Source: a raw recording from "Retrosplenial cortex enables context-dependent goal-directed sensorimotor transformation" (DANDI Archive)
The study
Thirsty head-fixed mice lick for water within 1 s of a brief whisker deflection, rewarded only in one of two background noises; licking after a tone is always rewarded. The authors image dorsal cortex to ask how context changes the flow of activity from sensation to movement. In some sessions a blue laser targets one cortical site per trial.

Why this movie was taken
It is one of many recordings, here a calcium-insensitive control (mouse PB197, tdTomato inferred, probably no ChR2). Brightness changes reflect blood, movement or stray light, not calcium. One dF/F panel shows left dorsal cortex through the skull: anterior right, lateral up, midline at the bottom; the top right corner is outside the brain. Four 5 s trials are joined, so the picture jumps every 5 s; 0.1 s per frame. Events (laser lasts 1 s from each): 1.0 s no stimulus, brown noise (unrewarded context), no lick, laser x 27%, y 60%; 6.0 s tone, pink noise (rewarded context), lick ~6.3 s, water, laser 38%, 89%; 11.0 s whisker, lick ~11.5 s, water, laser 38%, 17%; 16.0 s no stimulus, lick ~16.4 s, no water, laser 27%, 46%. Scale -2.8% (black) to +5.1% (white), each pixel's 25th percentile subtracted; no haemodynamic or motion correction. Pixels 27.8 µm.

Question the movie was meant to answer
Without a calcium signal, does brightness change around the laser, stimuli or licking, and if so where and when?

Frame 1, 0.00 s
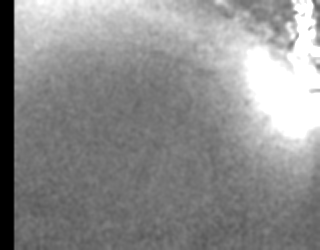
The system is the left dorsal cortex of an awake mouse, seen through the skull: whisker and other sensory areas lie toward the back and side, while motor and licking-related frontal areas lie toward the nose. In the task, a whisker deflection excites somatosensory cortex, and activity can then spread to frontal motor areas that help drive the lick, with background noise telling the mouse whether licking will pay. Here the neurons probably carry tdTomato, whose fluorescence does not follow calcium, so spiking cannot brighten the image directly. Activity could still act through blood: active tissue dilates its vessels over a second or so, and haemoglobin absorbs the light. The trials therefore test what blood, movement and laser light contribute.

The mouse is now one second before the first laser pulse, with no stimulus yet. Most medial and central cortex is even and near baseline, with only faint vessel-like lines, but the anterolateral margin already exceeds the top of the scale and the posterolateral rim is mildly raised. Because the anterior signal is so strong and runs past the brain's edge, stray light or movement of tissue there is more likely than blood. It cannot be a response to the coming laser or a lick cued by this trial.

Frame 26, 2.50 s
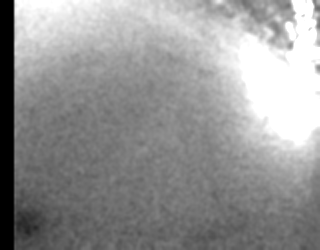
The cortex under the laser shows no local response: through the one-second pulse, the targeted patch of posterior cortex keeps the same even texture as its neighbours, and no focal bright or dark spot is left half a second after it ends. That fits tissue without ChR2 and a reporter blind to calcium, and it suggests that this pulse adds little stray light at the target and causes no clear local blood change.

What does vary lies at the edges. The posteromedial corner, by the midline, dips at 1.7 s and again at 2.3 s, and weaker dips of the same kind, roughly half a second apart, were already present before the pulse. Such waxing and waning, away from the target, suggests changing blood in a large midline vein or small brain movements, perhaps paced by breathing. The anterolateral signal was already contracting from 0.6 s, before the laser, and spreads abruptly at 1.8-1.9 s, while the laser is still on, as the pattern outside the brain changes. Neither step matches the laser's start or end, so a small spontaneous face or body movement is likelier.

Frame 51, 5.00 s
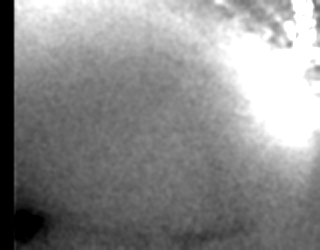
The cortex settles without any delayed response to the laser. Through 4.6 s, more than two seconds after the pulse, the targeted posterior patch still matches its surroundings, so even a slow blood response there is absent or too small to see. The posteromedial corner keeps dipping and recovering, at 3.0, 3.5, 4.2 and 4.7 s, and near 4.2 s a faint dark line, probably a surface vessel, shows in anteromedial cortex. This is probably ongoing change in blood or small brain movements.

The clearest event comes at 4.7-4.8 s, when the posterolateral rim falls by 2-3% within 0.2 s while the front hardly changes. No stimulus or lick is listed and the laser has been off for more than two seconds, so a spontaneous movement shading the lateral edge is likely, and lateral cortex can dim without laser or licking.

The current frame opens the second trial, so its change is a join between recordings. The posteromedial corner is already below the scale and a dark band follows the midline, suggesting more blood in the superior sagittal sinus or a shift of its edge. Starting state differs between trials; one trial per context cannot attribute this to the noise.

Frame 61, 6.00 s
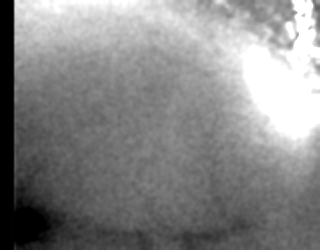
The cortex spends this second waiting, with no stimulus. The midline band, probably the sagittal sinus or its shifting edge, persists throughout, so it belongs to this trial's state rather than to the tone. The posteromedial dark area grows to about 5.3 s, when a thin vessel-like line also shows in anteromedial cortex, shrinks by 5.5 s, and is larger again at 6.0 s. Such sub-second swings are probably breathing-related blood or brain movement.

Nothing abrupt has happened yet as tone and laser begin. The anterolateral signal has been contracting slowly since the trial opened, losing about a third of its area in this second, and at 6.0 s it has only edged back a little further, with a small change outside the brain. Because the contraction started well before tone or laser, neither can have caused it; in the first trial, too, the front contracted before the pulse. A slowly changing face posture or drifting blood could do this. The medial laser target shows no focal spot.

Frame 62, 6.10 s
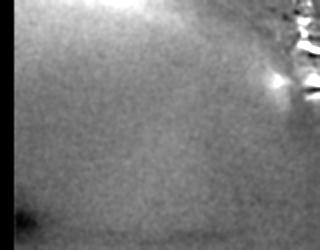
The mouse is probably starting to move in response to the tone. Within 0.1 s the anterolateral signal collapses from a broad patch above the scale to a small spot at the brain's edge, while the pattern outside the brain rearranges. In other mice, sounds evoke face and body movements at about this latency, and jaw opening precedes tongue contact, so movement could begin before the lick registered at about 6.3 s. No body part is visible here, so this is inference.

The posteromedial dark area shrinks and the midline band fades in the same step. Opposite changes at distant edges argue against uniformly added laser light and fit a small brain shift or redirected stray light. Blood responses to neural activity usually take several tenths of a second, too slow for this. The midline target still shows no focal spot, though laser and tone coincide. In a calcium-reporting mouse, such a drop could be mistaken for fast frontal inhibition.

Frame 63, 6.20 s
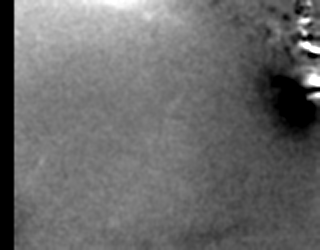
The mouse is probably now moving toward its lick, registered about 0.1 s from now, and the front of the imaged field responds far more strongly than any blood signal could. In one 0.1 s step the remaining anterolateral spot swings from above the scale to below it, at least an 8% drop, and the darkness spreads medially along the brain's front edge with a soft halo over adjacent frontal cortex. The drop at 6.1 s was therefore the start of a full reversal, not a return to baseline.

The smooth halo without sharp vessel edges suggests that snout or jaw movement changes the light reaching the camera there. Meanwhile the posteromedial dark area almost vanishes, and faint light streaks appear along vessels in posterior and central cortex. They could be veins losing a little blood as movement starts, or a slight brain shift. The laser's midline target has no matching focal spot. Tone, laser and movement onset still overlap, so this trial alone cannot separate them.

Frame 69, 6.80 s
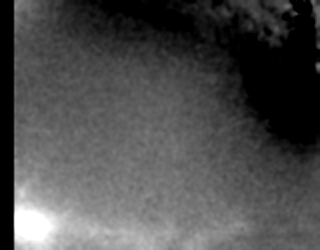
The mouse is now probably licking and drinking, with its registered lick at about 6.3 s, and the edges of the cortex change in opposite directions. The posteromedial corner climbs above the scale by 6.5 s and stays there. The midline brightens with it, beginning in the same step as the frontal drop at 6.1 s and building until about 6.9 s. A vessel leading to that corner turns light at 6.3-6.4 s as a single line with no dark edge beside it, which fits a vein holding less blood, or the brain moving against the skull, better than a sideways shift. In other mice, veins draining to the sagittal sinus lose haemoglobin as soon as running starts [PMC11931294]; licking may do something similar.

The midline band passes the laser target, but it keeps building while the laser should be steady and is brightest farther back, so laser scatter is unlikely.

The anterolateral dark area grows, shrinks at 6.5 s, then expands strongly, suggesting repeated snout or jaw movement. Mice lick at 6-8 Hz [PMC9075950], too fast to follow at 10 frames per second. From 6.4 s the lateral rim also falls, dropping below the scale by 6.8 s: probably shading or movement, with a blood contribution possible. Central cortex changes much less.

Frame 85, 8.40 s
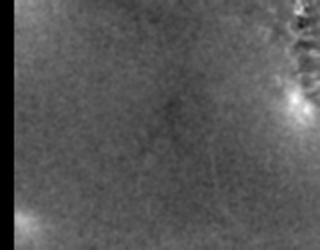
The mouse is probably still drinking, then stops or changes posture. From 6.8 to 7.6 s the dark area spreads from the front and lateral rim across the lateral cortex, and even central cortex dims, to about 3% below its level before the tone. The laser ended near 7.0 s, yet the dimming deepens afterwards, so direct laser light cannot explain it. Its build-up over a second after the lick would suit a widespread rise in blood volume, as seen in other mice during movement.

The recovery separates two parts. At the front it comes in jumps: the darkness shrinks within 0.1 s at 7.8 s, returns at 8.0 s, lifts at 8.3 s, and the anterolateral bright spot is back by 8.4 s, with the lateral rim partly recovered. Face or body movement altering the light probably drives these jumps. Central cortex recovers more smoothly and by 8.4 s is still about 1.5% below its pre-tone level, as slowly draining blood would leave it. Dark branching lines in anterior-central cortex at 7.9-8.1 s, fainter by 8.4 s, look like surface vessels that filled or shifted. The posteromedial brightness and midline band fade more gradually.

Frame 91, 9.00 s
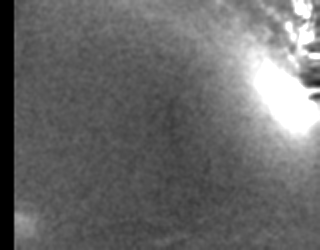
The mouse is probably still moving its face or shifting posture, though no stimulus or lick is listed here and the laser went off about two seconds ago. The anterolateral signal grows slightly by 8.7 s, almost vanishes at 8.8 s, then jumps above the scale at 8.9 s and spreads farther into frontal cortex by 9.0 s, with the pattern outside the brain changing too. Blood volume could not swing this fast, and neither tone nor laser is needed to produce it. That weakens a laser explanation for the similar collapse at 6.0-6.1 s, without excluding it.

A thin light line in anterior-central cortex, along a surface vessel, is sharp at 8.8 s and nearly gone by 9.0 s, while a dark branch lateral to it, present since 7.9 s, remains; changing vessel contents or a slight brain movement could do this. The posteromedial brightness flickers and ends weaker. Central cortex is steady but still about 1.4% below its level before the tone, so the dimming seen around 7.6 s has only partly recovered. This slow remainder, unlike the rapid frontal swings, would suit blood volume.

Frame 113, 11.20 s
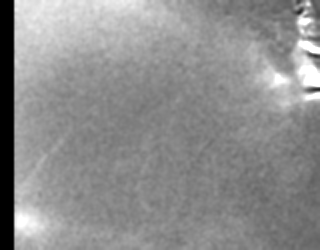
The mouse is probably beginning to move after the whisker deflection at 11.0 s, about 0.3 s before its registered lick. Within 0.1 s of the deflection, by 11.1 s, the broad anterolateral signal collapses to a small spot and the pattern outside the brain rearranges, much as before the lick to the tone. No such collapse came at the first laser onset, without stimulus or lick, which favours face movement over laser light, although laser sites also differed.

A thin light line appears along a vessel in posterior cortex, and the posteromedial corner rises from 11.1 s to near the top of the scale at 11.2 s. The corner had only been fluctuating before, and was at a low point at 11.0 s, so this rise starts with the movement. Veins near the midline losing blood, or a small brain shift, could explain it.

Before the join at 10.0 s the second trial ended with the anterolateral signal broad, but with central and lateral cortex still below their pre-tone levels, as slow blood recovery would leave them. After it, the posterolateral rim is already strongly raised and dims slightly by 11.2 s, so it is no whisker response in sensory cortex. The lateral laser target shows no focal spot.

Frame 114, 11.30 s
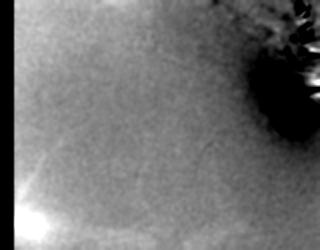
The mouse is probably now well into the movement that leads to its lick, still about 0.2 s away. The remaining anterolateral spot swings from above the scale to below it in one 0.1 s step, and the darkness covers the front edge of frontal cortex with a smooth halo. This is too fast and too large for blood volume, and the pattern outside the brain changes with it.

The same reversal came at 6.2 s, after a tone and with a different laser site, while the first laser pulse, without a lick, produced none. In a laser-free recording of this same mouse, the front also reverses within about 0.25 s of a tone and before the lick, while the midline brightens. A shared snout or jaw movement is therefore the likelier cause, although here laser onset still precedes both.

The posteromedial corner brightens and spreads along the midline, earlier relative to the lick than in the tone trial. The vessel leading toward it stays light without a dark edge, so a vein holding less blood is at least as plausible as a held brain shift. Neither the lateral laser target nor posterolateral whisker cortex shows a focal response.

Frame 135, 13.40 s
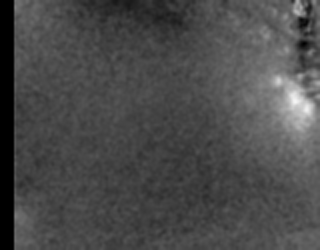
The mouse is probably licking and drinking, then ends that movement, and the cortex repeats the tone trial's sequence. The lateral rim drops about 2% in one step at 11.5 s, as the lick registers, and is below the scale by 11.9 s; lateral darkness is most extensive near 12.5-12.7 s, about 1.1 s after the lick, much like the earlier delay. The rim darkening reaches the lateral laser target, but it also occurred with a midline target and deepens after the laser ends, so laser light is unlikely.

Two components now separate. Between 13.2 and 13.4 s the anterolateral signal flips from below scale to bright, and the posteromedial corner, bright until then, almost vanishes. This shared, quick reversal favours a held head or brain displacement being released over blood refilling the sinus. Central cortex instead dims gradually, reaching its lowest level near 13.0 s, about 2.6% below its level before the whisker stimulus, and is still about 2% below at 13.4 s. The midline band fades over the same second. This slower part better fits widespread blood, much as after the tone, where the centre dimmed slightly more and over a similar time.

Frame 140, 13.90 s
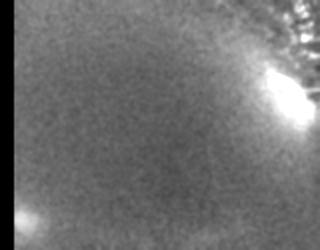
The mouse is probably still making rapid face or jaw movements, perhaps licking or swallowing leftover water, almost two seconds after the laser went off. The anterolateral signal fades at 13.6 s, brightens at 13.7 s, nearly vanishes at 13.8 s and then floods above the scale at 13.9 s. This frame-to-frame alternation would suit a rhythm near 5 Hz, but a rhythm above that could look different at this frame rate, and no mouth is visible. Blood volume cannot swing this way.

The posteromedial corner is bright again by 13.5 s and strongest at 13.6 s, along with a streak by the anterior midline, when the anterolateral signal is weak, so whatever released at 13.4 s returned at once. The lateral darkness shifts to the posterolateral corner by 13.6 s and has mostly lifted by 13.7 s, a speed that points to shading or movement.

Central cortex gains about 0.6% at 13.5 s, so part of its dimming was probably movement or shading too. It then levels off about 1% below its level before the whisker stimulus, as after the tone, which leaves room for slowly draining blood.

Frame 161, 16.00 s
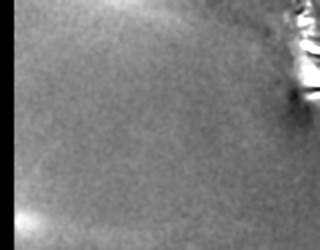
The mouse is probably already moving toward a spontaneous lick, with no tone or whisker deflection to prompt it. The anterolateral signal is broad and above the scale through 15.8 s, collapses to a small spot at 15.9 s, and by 16.0 s has faded to near baseline with a faint dark fringe at the brain's edge, as the pattern outside the brain changes too. A sensory stimulus is therefore not needed. This collapse starts about 0.1 s before the listed laser onset and 0.5 s before the lick, whereas in the earlier lick trials it came 0.1 s after onset. That strengthens facial movement over laser light.

Before that, the mouse had probably quietened: the anterolateral signal stays broad from 14.2 s, without the earlier alternation, while central and lateral cortex remain below their levels before the whisker stimulus. After the join at 15.0 s, the posterolateral rim again starts raised, then dims by 16.0 s alongside the frontal drop, perhaps from the same movement. The posteromedial corner fluctuates, then brightens from 15.9 s with the frontal collapse, consistent with brain shift or veins losing blood. The posterior laser target shows no focal spot.

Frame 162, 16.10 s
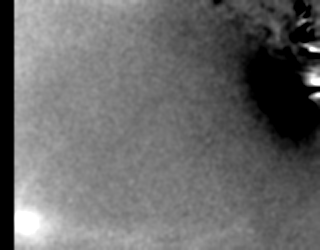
The mouse is probably now fully into the movement that precedes its spontaneous lick, about 0.3 s away. Frontal cortex near the anterolateral edge, still close to baseline at 16.0 s, falls below the scale within 0.1 s, a drop of roughly 3% or more with a smooth halo. That is too fast for blood volume, and the pattern outside the brain rearranges too, so facial movement altering the light remains likeliest.

This fall follows laser onset, but it completes a collapse that began at 15.9 s, before the laser. Across the three lick trials the collapse starts at 6.1, 11.1 and 15.9 s, from 0.1 s after to 0.1 s before laser onset and 0.2-0.5 s before the registered lick. Laser light cannot have started this one, and the mouse probably began its movement well before its tongue was registered.

The posteromedial corner brightens and widens as the front darkens, consistent with a brain shift or with midline veins losing blood. Posterior cortex is at most slightly and diffusely brighter, with no spot at the laser target.

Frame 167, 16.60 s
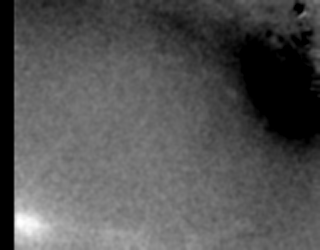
The mouse is probably now licking spontaneously, and the lateral cortex joins the movement-related change abruptly. At 16.2 s the posterolateral rim is still raised; by 16.3 s it has fallen below baseline while the anterolateral darkness spreads backward along the cortex edge, about 0.1 s before the registered lick. Such a one-step fall is too fast for blood volume, and the laser is already on and meant to be steady, so jaw or face movement altering the light is likelier. The rim then stays dark through 16.6 s, when a slower blood contribution could begin. No water is delivered, so neither reward nor drinking is needed for this lateral dimming.

The posteromedial brightness peaks near 16.4 s, with a midline band strongest at 16.4-16.5 s, then weakens by 16.6 s as the anterolateral darkness shrinks. The vessel leading toward that corner shows as a single light line, clearest at 16.2 s, so a vein briefly holding less blood, or a brief brain shift, could explain it, partly reversed by 16.6 s. The posterior laser target dims with its surroundings and shows no focal spot.

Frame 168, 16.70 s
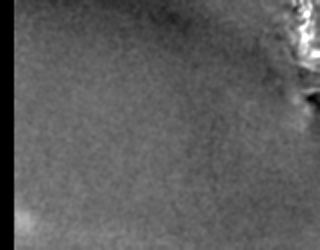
The mouse is probably closing its jaw or pulling back its tongue, about 0.3 s after the registered lick. The large anterolateral darkness vanishes in a single 0.1 s step: frontal cortex there rises from below the scale to near baseline, a gain of more than 2%, while the pattern outside the brain rearranges. Blood cannot clear from tissue that fast. The laser should stay on until about 17.0 s, so steady laser light cannot explain the release either, which supports facial movement. The lack of water might shorten licking, but the front also lightened briefly at 6.5 s in the rewarded tone trial, so this may be only a pause between movements.

The posteromedial brightness fades further in the same step, consistent with the brain shift easing. The lateral rim, however, stays dark, and central cortex is slightly dimmer. This part does not follow the frontal release, so a slower blood-volume rise could contribute, though shading from a different posture remains possible. The posterior laser target still shows no focal spot.

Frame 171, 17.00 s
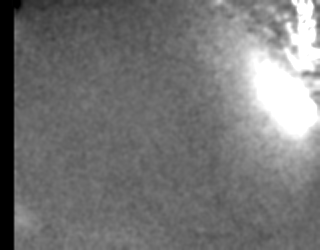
The mouse is probably ending its lick movement and relaxing its jaw, only 0.4-0.6 s after an unrewarded lick. Frontal cortex at the anterolateral edge goes from near baseline to small patches above the scale at 16.8 s, grows little by 16.9 s, then floods at 17.0 s. In the two watered trials, the bright signal was clearly restored only about 2 s after the lick, so a mouse that finds no water may stop sooner, though this is one trial and the release may again be brief. The rise begins with the laser still on; only the last jump could coincide with its end.

The lateral darkness meanwhile moves to the posterolateral corner, deepens near the bottom of the scale at 16.9 s and partly lifts by 17.0 s. That quick step of 1-2% is probably shading or movement, but the rim is still about 3% below its level before the lick although the front has been released, so a slower blood contribution remains possible. The posteromedial brightness almost disappears by 16.9 s, then faintly returns, consistent with small brain shifts or changing venous blood. The posterior laser target still shows no focal spot.

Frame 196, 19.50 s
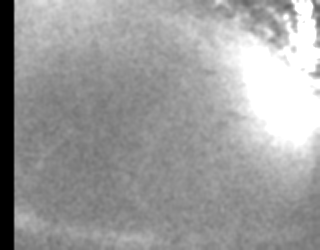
The mouse has probably finished licking, and the cortex now shows the clearest sign of slow blood change in the movie. With the anterolateral signal broad from 17.4 s, suggesting a quieter face, central and posterior cortex dim to about 17.8 s, 1.4 s after the lick, then brighten over nearly two seconds to end above their 17.0 s level. The lateral rim, held about 3% below its level before the lick, recovers from 18.3 s; its quickest part, by 18.6 s, follows a small change outside the brain at 18.4 s, so a posture shift may help there.

Surface vessels in posterior and central cortex look dark at 17.8 s and light at 19.1 s along the same paths, without paired edges. Vessels that fill and then narrow or empty would do this, since haemoglobin absorbs light; brain movement toward or away from the skull could contribute, a sideways shift little. In other mice, total haemoglobin in cortical vessels peaks about three seconds after running starts [PMC11931294], so a response on this scale is plausible.

Water is not required, and dimming after the laser's end, with no focal spot at its target, argues against direct laser light. The posteromedial corner still fluctuates, brightest at 18.2 s, so sinus blood or midline movement continues.

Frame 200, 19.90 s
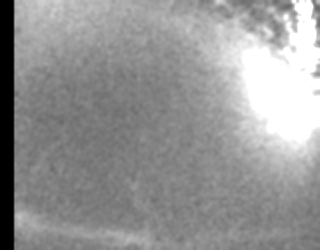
The mouse probably stays quiet, and its cortex drifts slowly as the last trial ends, more than three seconds after the lick. The anterolateral signal stays broad, shrinking only slightly, without the abrupt reversals seen around licking. Meanwhile central and posterior cortex dim by up to about 0.5%, partly undoing the brightening noted at 19.5 s. A gentle return of blood volume would fit, though such a small drift could also be spontaneous or follow the slight anterolateral retreat. A thin, light curved line in central-medial cortex, clearest at 19.7 s, and a sharper midline band suggest a vessel and the sinus holding less blood, or moving slightly.

Across the four trials, brightness without a calcium signal changes most around licking, first at the anterolateral edge and along the midline, then along the lateral rim, with a slower central dimming. No laser target showed a focal response, nor did whisker cortex after its single stimulus. In the last trial the frontal collapse began just before laser onset, and the lateral rim had dimmed at 4.7 s with neither laser nor lick, so laser light is not needed for these changes; a small diffuse contribution is still not excluded.

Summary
In this task, whisker input excites sensory cortex, and activity can spread to frontal areas that drive licking. Here the probable tdTomato reporter does not follow calcium, so the movie shows blood, movement and light, not spiking. In the first trial, without a lick, the laser pulse (1.0-2.0 s) brought no step at its start or end; the posteromedial corner fluctuated throughout, and the lateral rim fell at 4.7 s with laser off. Before the licks at about 6.3, 11.5 and 16.4 s, the anterolateral edge switched from bright to dark (starting at 6.1, 11.1 and 15.9 s), probably because the face or jaw moved. The midline and posteromedial corner brightened with it, suggesting veins losing blood or brain shift. Darkness then spread along the lateral rim, deepest near 7.6 and 12.7 s after watered licks. Fast swings continued without laser at 8.7-9.0 and 13.6-13.9 s. Central cortex dimmed more slowly after each lick; after the last it was lowest at 17.8 s, then brightened as vessels turned from dark to light, the best evidence for blood.

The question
Largely answered. Brightness clearly changes without a calcium signal, mainly around licking: at the anterolateral edge from 0.2-0.5 s before the registered lick, with opposite change at the midline, then along the lateral rim, with central dimming of about 1-3% over one to two seconds. In the tone and whisker trials, central cortex was still almost 1% below its starting level when the trial ended. No laser target showed a focal spot, and whisker cortex showed no focal response after 11.0 s. Movement is the likelier cause than laser light: the first laser trial, without a lick, lacked the reversal; the last reversal began about 0.1 s before laser onset; and a laser-free recording of the same mouse shows the same reversal and midline brightening between tone and lick. With single trials and changing laser sites, small diffuse laser effects and small sensory responses are not excluded.

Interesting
1. The posteromedial corner and midline brightened in all three lick trials, starting in the same 0.1 s step as the frontal drop and so before the registered lick. In other mice, veins draining to the sagittal sinus lose haemoglobin as running starts [PMC11931294]; the vessel leading to the corner turned light without a dark edge, which would fit. Confidence is high that it occurred, moderate to low on cause. Vessel tracking with a haemoglobin-sensitive wavelength would separate blood from brain movement.

2. The anterolateral bright signal returned about 0.6 s after the unrewarded lick, but only about 2 s after watered ones. It may report how long the mouse keeps licking or swallowing. Confidence is low, with one unrewarded lick. Jaw and tongue video over many trials, with water occasionally withheld or given unexpectedly, would test this.

3. Central cortex dimmed until 1.4 s after the unwatered lick, then brightened along vessel paths by 19.1 s, a delay close to that of the deeper dimming after watered licks (1.3-1.5 s). Blood volume could rise with movement or arousal, without reward. Confidence is moderate for slow change, low to moderate for blood. Pupil and body recording with two-wavelength reflectance, in laser-free trials, could test it.

